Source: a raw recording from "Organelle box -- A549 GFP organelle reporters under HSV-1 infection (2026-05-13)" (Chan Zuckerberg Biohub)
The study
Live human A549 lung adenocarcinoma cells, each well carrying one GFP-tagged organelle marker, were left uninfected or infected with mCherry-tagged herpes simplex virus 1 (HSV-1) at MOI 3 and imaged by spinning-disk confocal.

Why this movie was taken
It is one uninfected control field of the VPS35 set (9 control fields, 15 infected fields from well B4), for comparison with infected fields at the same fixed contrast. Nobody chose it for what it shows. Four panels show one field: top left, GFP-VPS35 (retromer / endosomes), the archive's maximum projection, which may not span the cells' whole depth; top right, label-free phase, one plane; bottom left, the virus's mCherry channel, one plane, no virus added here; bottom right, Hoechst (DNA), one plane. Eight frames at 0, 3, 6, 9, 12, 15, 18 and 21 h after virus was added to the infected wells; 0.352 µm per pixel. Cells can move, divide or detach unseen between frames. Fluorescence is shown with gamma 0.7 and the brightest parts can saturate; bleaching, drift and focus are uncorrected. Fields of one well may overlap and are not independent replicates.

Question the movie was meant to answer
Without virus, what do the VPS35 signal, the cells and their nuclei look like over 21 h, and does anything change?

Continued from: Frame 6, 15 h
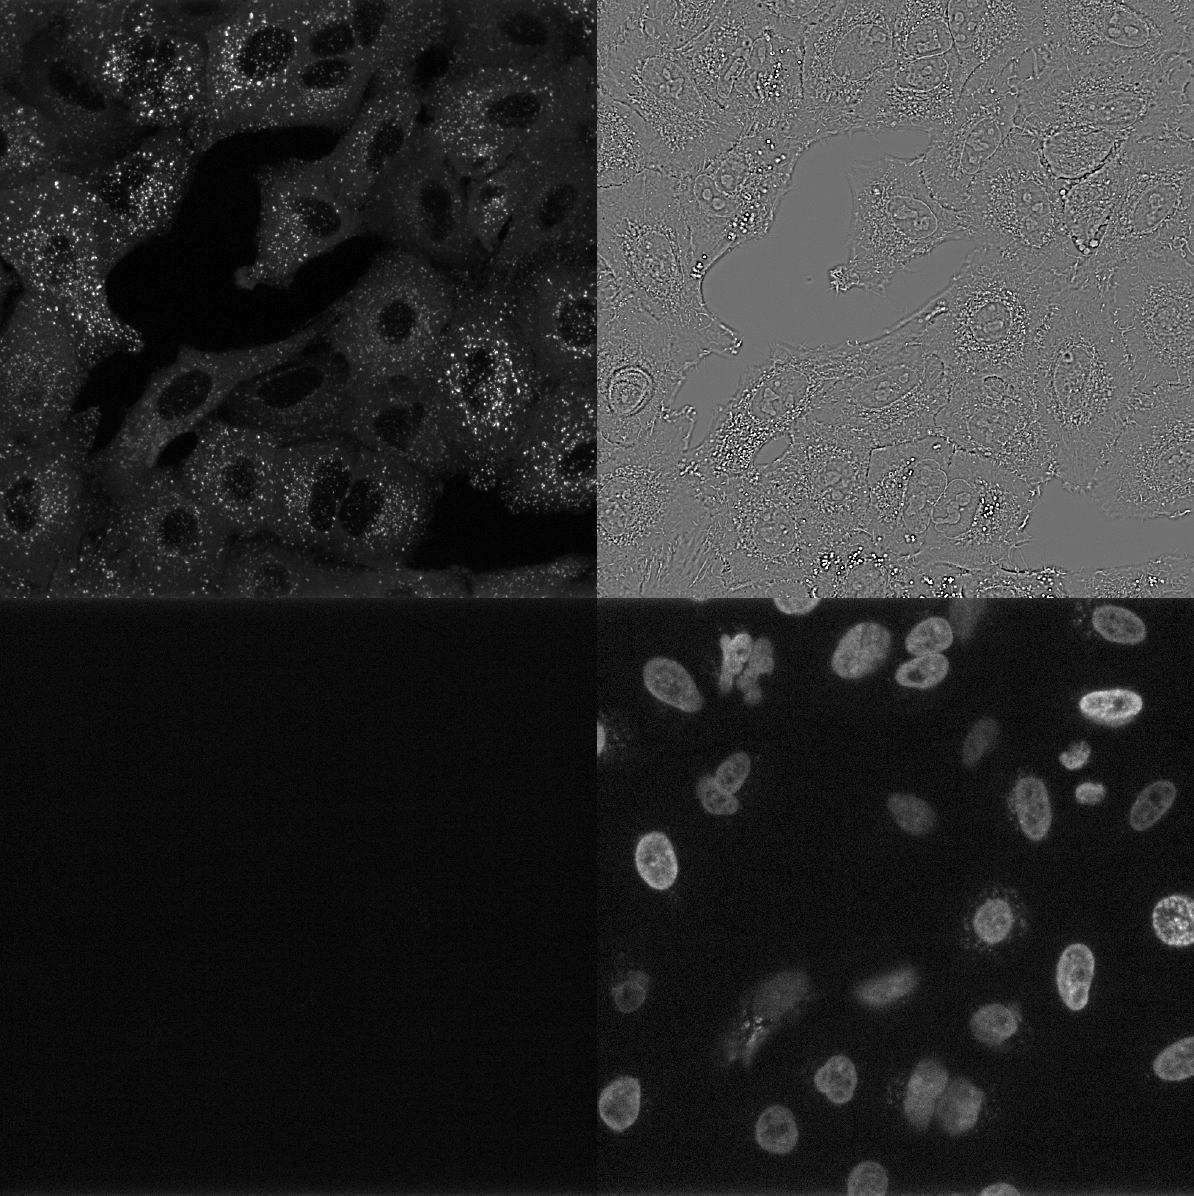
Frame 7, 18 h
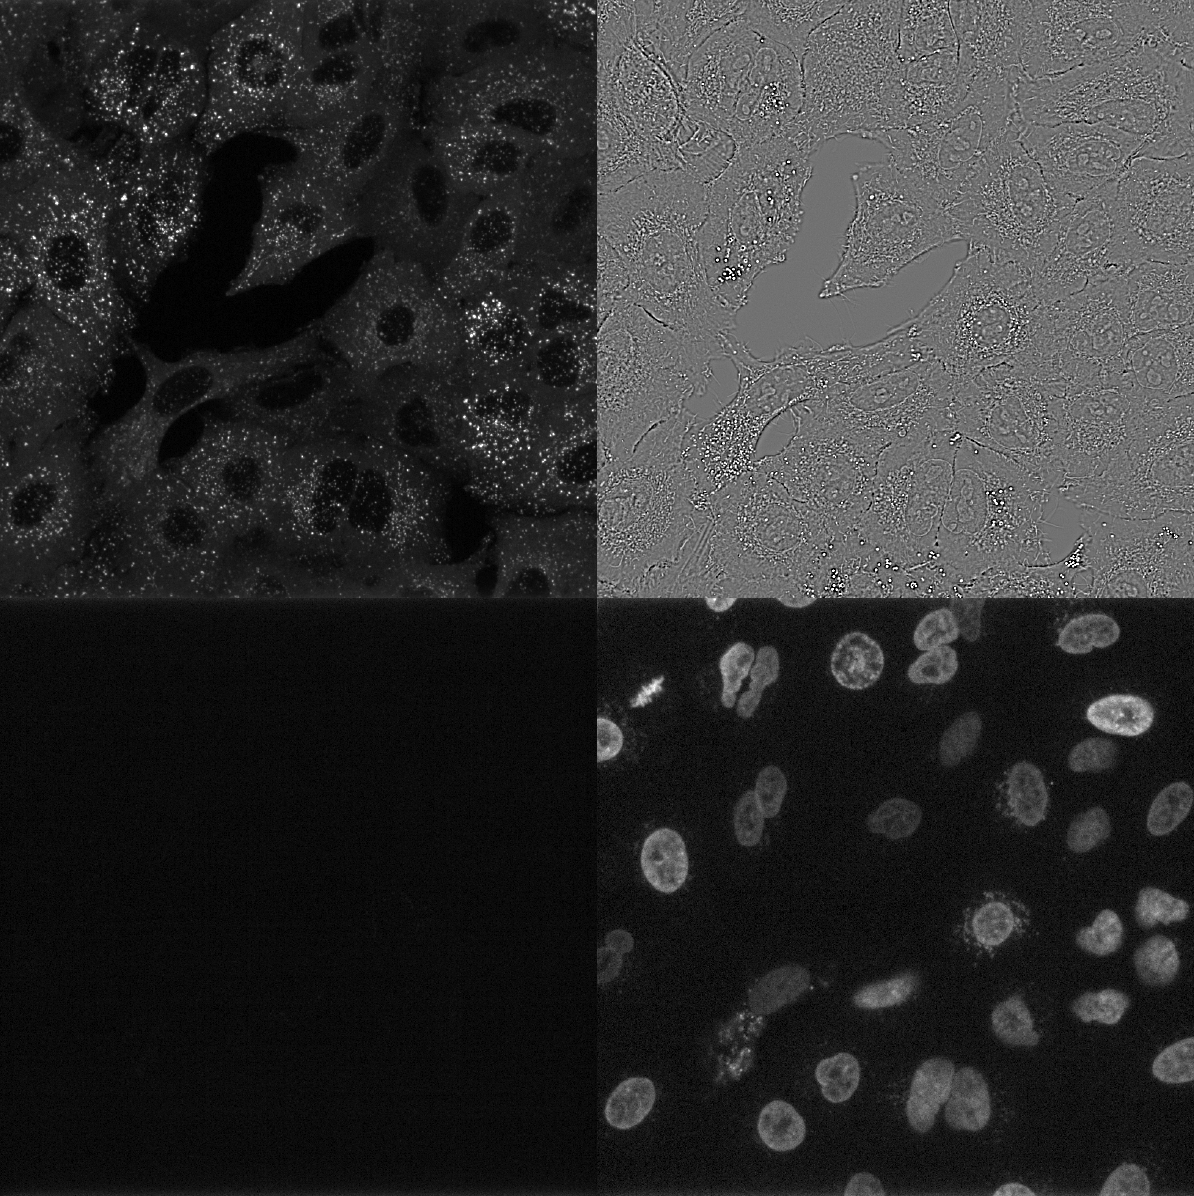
The population is in active proliferation, and this interval gives the clearest evidence so far. The nucleus with clumped chromatin at the right edge is replaced by two irregular nuclei about 19 µm apart, supporting the prophase reading. Beside it, the elongated nucleus of the cell packed with bright VPS35 puncta is also replaced by two, about 26 µm apart. That cell's puncta are now split into two perinuclear groups, so both presumed daughters probably inherited retromer-bearing endosomes.

One upper-left cell is caught in mitosis, its chromosomes condensed into a bright, narrow plate typical of metaphase. In the upper island, another nucleus has become round with coarse chromatin clumps and a bright rim, probably entering prophase.

The second daughter pair now has larger, dimmer nuclei about 26 µm apart, consistent with chromatin decondensing in G1. The fragment-like cluster has smoothed into two parallel bodies. The formerly isolated cell has lost its sharp phase ring as it flattened, and its dim DNA now shows as two touching bodies in one cell, so its own nucleus is lobed or double. Neighbouring cells continue to narrow the bare areas, and mCherry remains empty.

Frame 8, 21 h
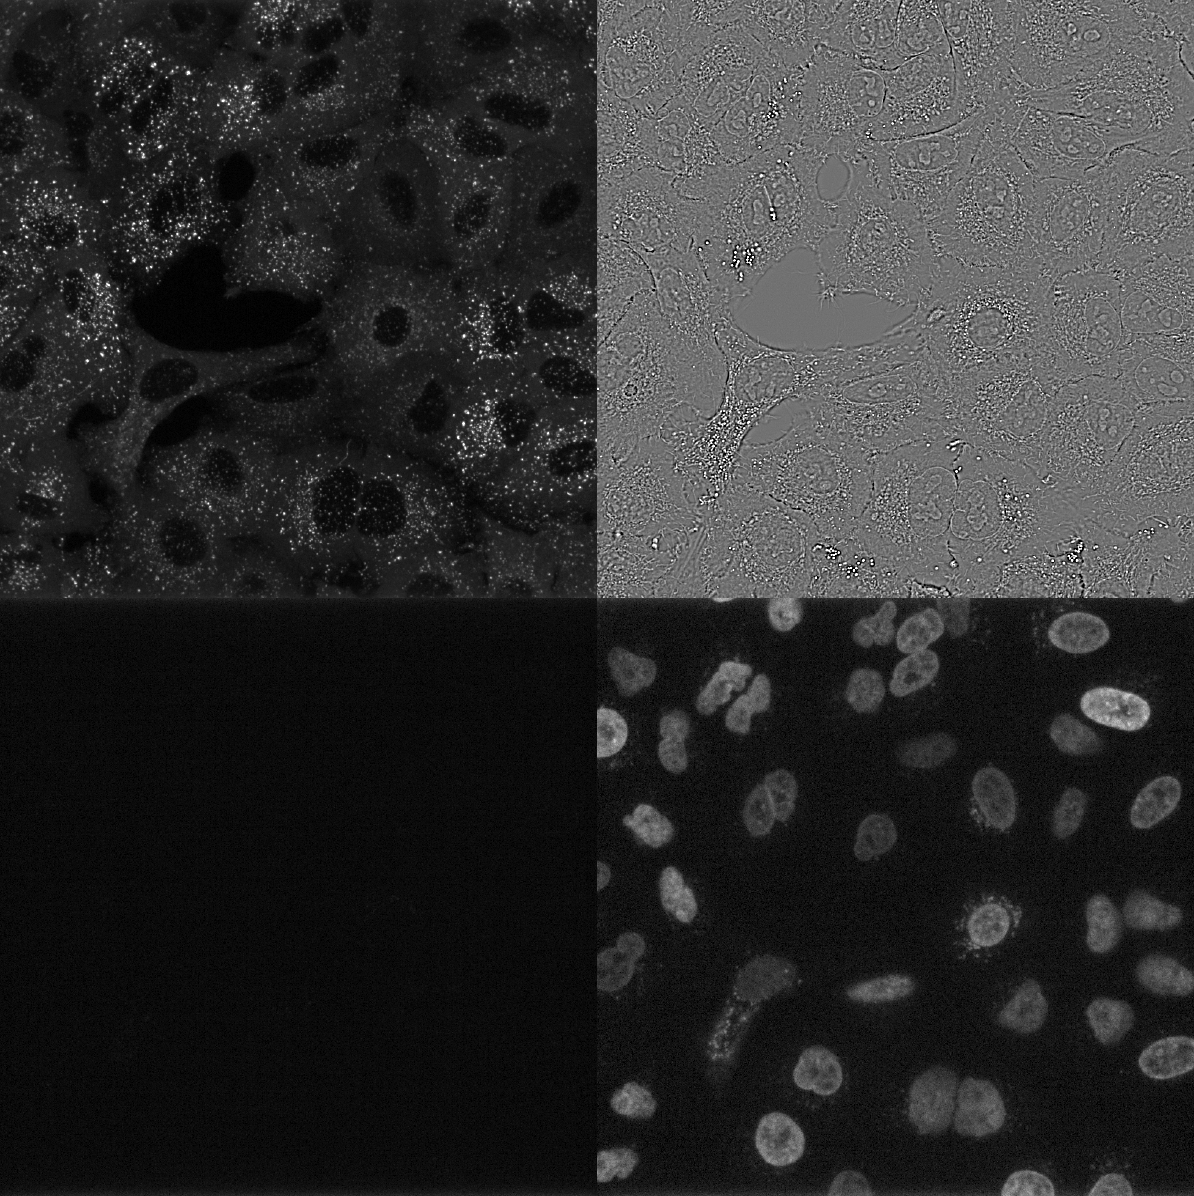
The population is dividing quickly and filling its space. The metaphase plate is gone, replaced by two nuclei about 29 µm apart, so that cell has very probably completed anaphase and cytokinesis. The suspected prophase nucleus is also replaced by smaller, smooth-textured nuclei, supporting that reading, although the lobed upper partner is a less certain match. Next to the bare area, one large oval nucleus has become two about 27 µm apart, each with a dense group of VPS35 puncta, so retromer-bearing endosomes probably went to both daughters. A lower-left nucleus has probably divided too, leaving two compact, clumpy ones about 23 µm apart, again each beside puncta.

Protruding cells have met across the bare channel, pinching off a small hole and shrinking the main one, while the lower-right gap has closed.

Over 21 h without virus, VPS35 stays punctate over haze, with persistent cell-to-cell differences and local rearrangement around nuclei, though its signal per cell area dims by about a quarter. Lobed and paired nuclei keep reshaping and Hoechst specks persist. mCherry shows no virus-like filling, only barely detectable signal at some of those specks, probably autofluorescence or bleed-through. Neither nuclear irregularity nor perinuclear puncta alone would therefore indicate infection.

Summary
These A549 cells keep retromer sorting running while they spread, migrate and divide. GFP-VPS35 marks puncta, probably retromer-coated endosomes, over a cytosolic pool largely excluded from nuclei. In other cells, Rab7a and SNX3 recruit retromer to endosomes, where it sorts cargo toward the Golgi or cell surface (PMC6031384). The pattern persists from 0 to 21 h, as puncta regroup around some nuclei and differ in abundance between neighbours.

From 0 to 9 h the cells mainly spread and push protrusions, probably actin-driven, into bare substrate. Proliferation becomes evident at 12 h, when a free-margin cell is replaced by two presumed daughters. A second pair follows at 15 h. At 18 h two more pairs appear, one cell is in metaphase, and another is probably entering prophase. By 21 h the metaphase cell has very probably divided, and further daughter pairs are present. Division and migration together cut bare substrate from about 37% of the field to 6%. Lobed and paired nuclei reshape throughout, often without visible chromosome condensation.

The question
Without virus, VPS35 stays punctate over haze, with no sustained redistribution, but it dims: signal per cell area falls by about 24% and detected puncta per cell area by about 20%, mostly by 12 h. Two other control fields of this well dim by 23–24%. Bleaching, thinning as cells spread, focus and less tagged protein cannot be separated, and dimming alone can hide puncta. The cells change from islands into a nearly continuous sheet. Nuclei become more numerous: roughly 30 bodies from 0 to 12 h but about 44 at 21 h, although lobed nuclei and movement across the field edge make this approximate. Condensed chromosomes are clearest at 18 h. Irregular nuclei exist from 0 h. mCherry shows no virus-like filling, only barely detectable signal at some Hoechst specks.

The movie answers the visual question clearly for this field. It cannot show infection effects alone; in one infected field checked, mCherry fills many cells, Hoechst moves to nuclear rims by 12 h, and puncta density falls much further, by about 65%.

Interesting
1. VPS35 abundance may be inherited. The puncta-rich cell on the right appears to leave two puncta-rich daughters (15 to 21 h), and the one beside the bare area does likewise (18 to 21 h). This could reflect shared endosomes or a clonal difference in tagged-protein expression. Confidence is moderate, as the divisions were unseen. Tracking lineages every 5–10 min and comparing sister with unrelated-cell intensities would test it.

2. Lobed nuclei can become smoother. In the lower cluster, fragment-like bodies at 0 h read as two touching nuclei by 3 h and two large, smooth ones at 21 h. From 15 h, phase lines resembling a cell border run into the cleft between them, and puncta gather on their far sides, so two neighbouring cells are more likely than one binucleate cell. Confidence in the shape change is high; in two cells, moderate. Z-stacks with lamin and membrane markers, plus DNA-content measurement, would help.

3. Divisions cluster late in this field. Nuclear counts stay flat to 12 h, then rise, and a second control field behaves similarly. A third has separating chromosome sets at 0 h and a metaphase plate at 3 h, so a well-wide block after plating or handling is unlikely; local synchrony or chance fits better. Confidence is low to moderate. FUCCI reporters and more independent wells would distinguish these.

